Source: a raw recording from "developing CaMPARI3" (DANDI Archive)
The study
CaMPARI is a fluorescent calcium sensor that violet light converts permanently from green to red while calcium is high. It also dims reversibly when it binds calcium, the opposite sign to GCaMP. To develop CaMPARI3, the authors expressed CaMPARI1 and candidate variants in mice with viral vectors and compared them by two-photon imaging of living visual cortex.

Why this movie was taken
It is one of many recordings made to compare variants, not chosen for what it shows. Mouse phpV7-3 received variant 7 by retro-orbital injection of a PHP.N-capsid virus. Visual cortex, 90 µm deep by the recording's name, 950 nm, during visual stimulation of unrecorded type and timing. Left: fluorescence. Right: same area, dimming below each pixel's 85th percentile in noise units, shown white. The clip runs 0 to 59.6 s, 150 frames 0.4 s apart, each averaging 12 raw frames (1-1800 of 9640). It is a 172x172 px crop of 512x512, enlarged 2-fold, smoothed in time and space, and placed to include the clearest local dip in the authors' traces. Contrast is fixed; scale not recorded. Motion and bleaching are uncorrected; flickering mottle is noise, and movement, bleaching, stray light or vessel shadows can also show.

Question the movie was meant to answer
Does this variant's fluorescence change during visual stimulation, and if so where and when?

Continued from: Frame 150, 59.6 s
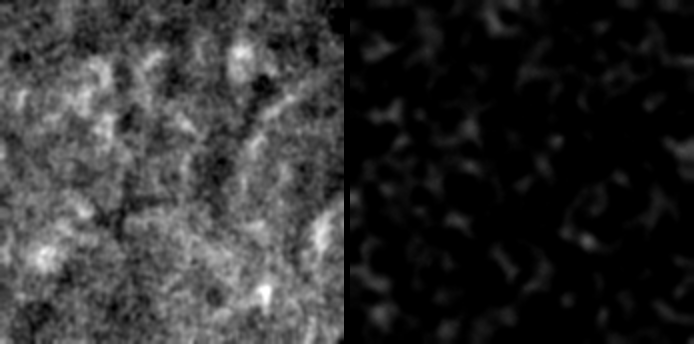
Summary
CaMPARI variant 7 sits in superficial cortex, probably in neurons. Spikes and synaptic currents let calcium in, the sensor binds it and dims, then recovers as calcium is pumped out and unbinds.

The neuropil began about 5% below its reference signal and rose toward it by about 4 s, opposite to a calcium rise and at the very start of the recording, where settling of light or detector is possible. It then fluctuated together by 1 to 3%, with dips near 7.6, 13, 24, 30, 38, 48 and 52 s. Tissue position and fine structure stayed constant throughout, so movement explains little of this.

One bright ring-shaped structure, probably a small neuron, behaved differently. It slipped from about 5 s, was lowest at 7.6 to 8.0 s, about 10% down, and recovered by 11.2 s. Shallower dimmings came near 13.5, 24, 30 and 38 s and stronger ones at 32 to 33, 48 to 49 and 52 s. Its side branch dimmed with it in most of these. At 44 and 57 s the cell was at or above its reference brightness. Repeated calcium entry is the likeliest cause.

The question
Partly. Fluorescence changes reversibly, and in the direction expected for calcium, in one probable cell body and its side branch. The clearest evidence is at 7.2 to 8.4 s, when the cell itself fades as a strong patch fills it in the map, followed by recovery at 11.2 s. The 32.8, 48.4 and 52.4 s frames show further events. Full brightness at 44 and 57 s shows that the loss is not bleaching.

The movie does not show that vision caused these events: stimulus timing is unknown and the crop was chosen to include a clear dip. The neuropil does dip, usually along with the cell, but so shallowly and uniformly that calcium in many fine inputs cannot be told from blood volume or light level. Fluorescent protein without calcium sensing also fluctuates in mouse cortex with visual stimuli and running (PMC12119086). One cell cannot tell us how well the variant performs generally.

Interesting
1. The probable neuron dims about three times more than its neuropil, roughly in proportion to its own brightness, without shifting, while other bright structures only follow the shared change. I am fairly sure the excess is local and moderately sure that it is calcium; a small local movement in depth is not excluded. Imaging with a calcium-insensitive second label and logged stimuli would test both.

2. The cell's recoveries look alike. Half of each loss is regained in roughly 1 to 2 s, about 1.6 s for the first event, although depths differ about twofold; the 52 s event pauses halfway. The sensor's unbinding may set the pace: purified CaMPARI1 has a half-time of about 2.4 s (PMC6202339), but variant 7's is unknown here. Confidence is moderate. Simultaneous electrical recording would separate unbinding from burst length.

3. The cell and the neuropil dip together for most of the minute (correlation 0.84 after 4 s), the cell perhaps 0.4 s later, but they part at about 19 to 20 s and the cell only follows weakly at 58 to 60 s. The cell may join most bouts of shared input. In other mouse visual cortex recordings the neuropil is also highly coherent over at least 200 µm (PMC5519560), although cells there follow it more loosely. Alternatively, the shared part may be blood volume or light. Confidence is low. Imaging a calcium-blind protein, recording vessel diameter and body movement, then blocking synaptic transmission locally, would help separate these.

